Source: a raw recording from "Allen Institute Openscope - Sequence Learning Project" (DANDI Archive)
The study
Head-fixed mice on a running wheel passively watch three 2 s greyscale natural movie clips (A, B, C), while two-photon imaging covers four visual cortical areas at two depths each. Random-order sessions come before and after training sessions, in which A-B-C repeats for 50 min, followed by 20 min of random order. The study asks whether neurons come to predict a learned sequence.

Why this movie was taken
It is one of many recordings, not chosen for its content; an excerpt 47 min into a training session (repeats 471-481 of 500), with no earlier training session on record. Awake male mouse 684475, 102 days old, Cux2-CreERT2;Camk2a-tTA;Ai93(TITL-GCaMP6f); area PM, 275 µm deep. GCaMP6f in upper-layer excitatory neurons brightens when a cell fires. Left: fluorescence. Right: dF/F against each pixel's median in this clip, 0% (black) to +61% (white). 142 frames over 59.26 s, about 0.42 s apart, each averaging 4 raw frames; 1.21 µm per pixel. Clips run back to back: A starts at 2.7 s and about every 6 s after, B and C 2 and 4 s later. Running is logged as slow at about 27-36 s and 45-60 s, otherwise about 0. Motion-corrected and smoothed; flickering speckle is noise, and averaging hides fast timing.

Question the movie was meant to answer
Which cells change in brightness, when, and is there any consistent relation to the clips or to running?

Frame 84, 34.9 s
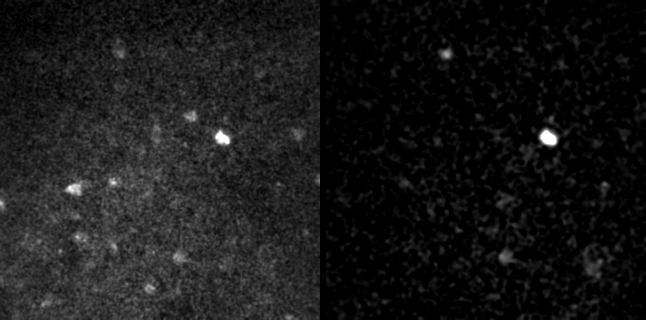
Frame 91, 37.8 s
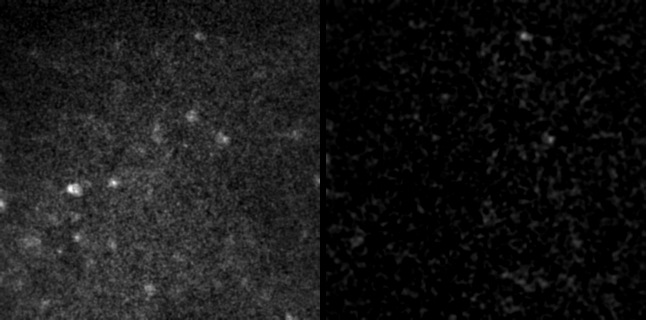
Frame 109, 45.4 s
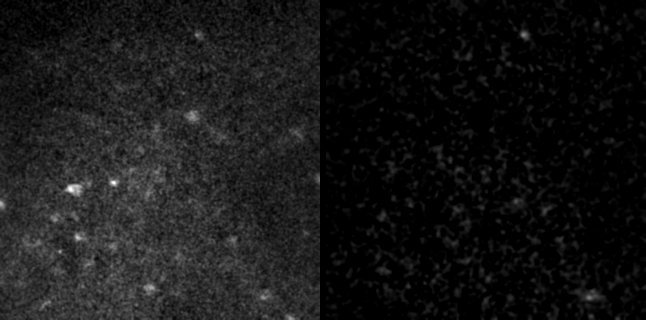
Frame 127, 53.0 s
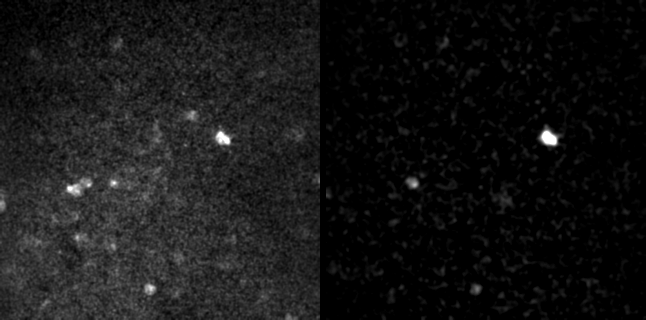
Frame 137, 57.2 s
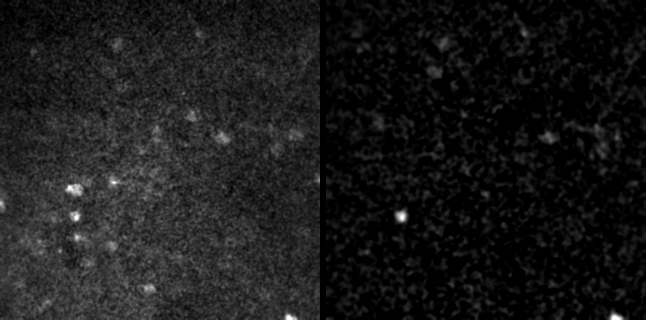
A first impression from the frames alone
Three separated sources reassemble in the same order at two A-to-B changes 24 s apart. Seen: at 34.9 s the upper C neuron is saturated, the upper soma is only moderate and a diffuse glow is present in the lower field; at 35.3 s the upper soma saturates. At 58.8-59.3 s the same places repeat: upper C neuron saturated first, upper soma weak then saturated one frame later, glow present. The notes treat the glow at 58.8 s as new, but it lies where it lay at 34.9-35.3 s. The upper C burst at 53.0 s came without the upper soma or the glow, so the group is not obligatory. Inference: a small ensemble with a preferred internal order, reached in only some cycles. It could be replay-like, state-gated or driven by B. Both events fall in running-logged periods, and the upper soma had already been active at 33.6-34.0 s, which weakens a simple order.

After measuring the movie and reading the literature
Three sources coincide twice, without a fixed order
Two brain cells and a fuzzy patch light up together at two moments 24 s apart in a repeating film sequence, but not in the same order, and in two other recordings the patch lights without them, so chance overlap of unreliable responses to the film is enough to explain it, though not proven.

The decisive test, joint events over all 500 repeats at native rate, cannot be run here. What follows rests on two events in ten cycles.

The reader saw two cells and a faint patch come on together at two A-to-B changes four cycles apart, and suggested a small ensemble with a preferred order.

The coincidence is real, in 2 of 10 cycles. An unguided map of everything raised at both moments returns the upper C soma, the upper soma, the patch, and a small spot that follows the patch. Above z 5 the patch is active in those four frames only. It is not a background change.

The same order is not supported. In the first event the upper soma starts about half a second or more before the upper C cell; in the second it starts after it. Its large rise does trail the upper C cell by two frames both times, but the second event is cut off by the end of the clip. Another soma joins only the first event, and the soma at 55.5 s is a neighbour.

A bound group is not required. With cycles permuted per source and film phase kept, groups as large are common in 8 of 9 test settings (p 0.12-0.99); one gives p 0.02. The test would have caught one more source with the patch's timing. Against this reading, the three pairs look unlikely when taken alone (p 0.0015-0.005, and no shuffle matches the triple); only the correction for having picked them from all pairs removes this (0.84-0.97). An ensemble is therefore undemonstrated, not excluded.

Other movies help with the patch. In 2 of 2 it lights without the upper C cell. Six of its eight onsets in three movies fall near the end of clip A (p 0.014 corrected for choice of boundary; 4 of 6, p 0.02, without the two discovery events; p 0.06 without the weak third movie). It answers only 6 of 26 A ends, and clip phase was not shown for the upper soma. The triple itself is absent from both movies, but the upper soma is silent there, so this says little.

Seen: the coincidence, the swapped onset, the patch's independence of upper C. Untested: what the patch is, and what releases these responses; slow running at both events leaves a shared state effect open.

One loose end: the upper C cell rises about 0.3 s before B in 3 of 3 A-to-B events, yet at 0 of 6 A ends in random order. Anticipation is conceivable; a speed-dependent late-A response is as good.

No dataset paper was found. Sparse, film-timed, gain-variable, overlapping responses are known in V1 (PMC8397750), as are recurring ensembles (PMC8376248). In this one field and mouse, the finding is most likely ordinary.

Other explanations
(a) Common state gating of these responses (about 24%). For: both events sit at tails of running bouts; the pre-selection p values above. Against: upper C rises at the A-to-B change at 52.6-53.0 s, during running, without the other two; in the fast-running random session the patch fires without upper C. Speed is given only in 3 s means, so untested within bouts.
(b) Small bound ensemble or replay-like group with internal order (about 8%). For: 2 exact recurrences; the uncorrected p values; 1 of 9 shuffle settings at p 0.02; upper soma's large rise lags upper C by two frames both times. Against: first onset swaps, the patch fires without upper C in 2 of 2 other movies, corrected tests are not significant.
(c) Driven by B (about 2%). Against: upper C is already raised in the frame labelled 0.27-0.39 s before B in 3 of 3 A-to-B events, and the patch fires at A-to-grey.
(d) Artefact (about 1%). Global brightness, motion and display scale: four compact places light up, and the patch is found at the registered position on another day. Averaging of 4 raw frames and smoothing cannot create co-located recurrences, but hide any order below 0.42 s; the median baseline and fixed scale do not matter, because traces came from the fluorescence panel. Excerpting matters most: 10 of 500 cycles, ending inside event 2, chosen by eye from about 27 sources.

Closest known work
Nearest, PMC8397750 (opened in part), mouse V1 L2/3 with repeated natural movies: responses are sparse episodes precise in film time, with gain that varies separately between episodes, and different neurons' episodes overlap in time. Same: film-phase episodes that come and go and overlap across cells. Differs: V1, week-scale variability, many trials. Left as new: only that such overlap is seen in one PM field in one mouse.
PMC8376248 (opened in part), V1 L2/3 ensembles found by coactivity tested with shifted surrogates; some appear in one session only, and temporal sequences are reported with seqNMF. Same: recurring coactive groups. Differs: established with long recordings; here there are two events and no corrected significance.
PMC10849505 (opened in part), V1 sequence training with gratings: elevated activity at the time of an omitted element; ramping before the next sequence present already at baseline. Relevant only to the upper C lead before B.
PMC7018721 (abstract only): natural images represented by sparse, variable populations.
PMC8967903 (abstract only): locomotion changes responses differently across higher visual areas.

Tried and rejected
Blind search for further members: only a small spot at (278,184) was added, probably the same structure as the patch.
Group significance by cycle shuffle: p 0.12-0.99 in 8 of 9 settings, 0.02 in one; implanting one copied source gives p 0.005.
Pairwise correlations: uncorrected p 0.0015-0.005, corrected 0.84-0.97; triple uncorrected 0 of 2,000. Simple nesting chance before selection 0.0015.
Same order: rejected from first onsets; lag of the large rise is the same in both.
Global background or scattered light as source of the glow: rejected.
B as driver: rejected.
Patch at A end: held in most variants, p 0.06 without rec_16014976 in the main window.
Native-rate lags, all 500 repeats and the other plane: not available.

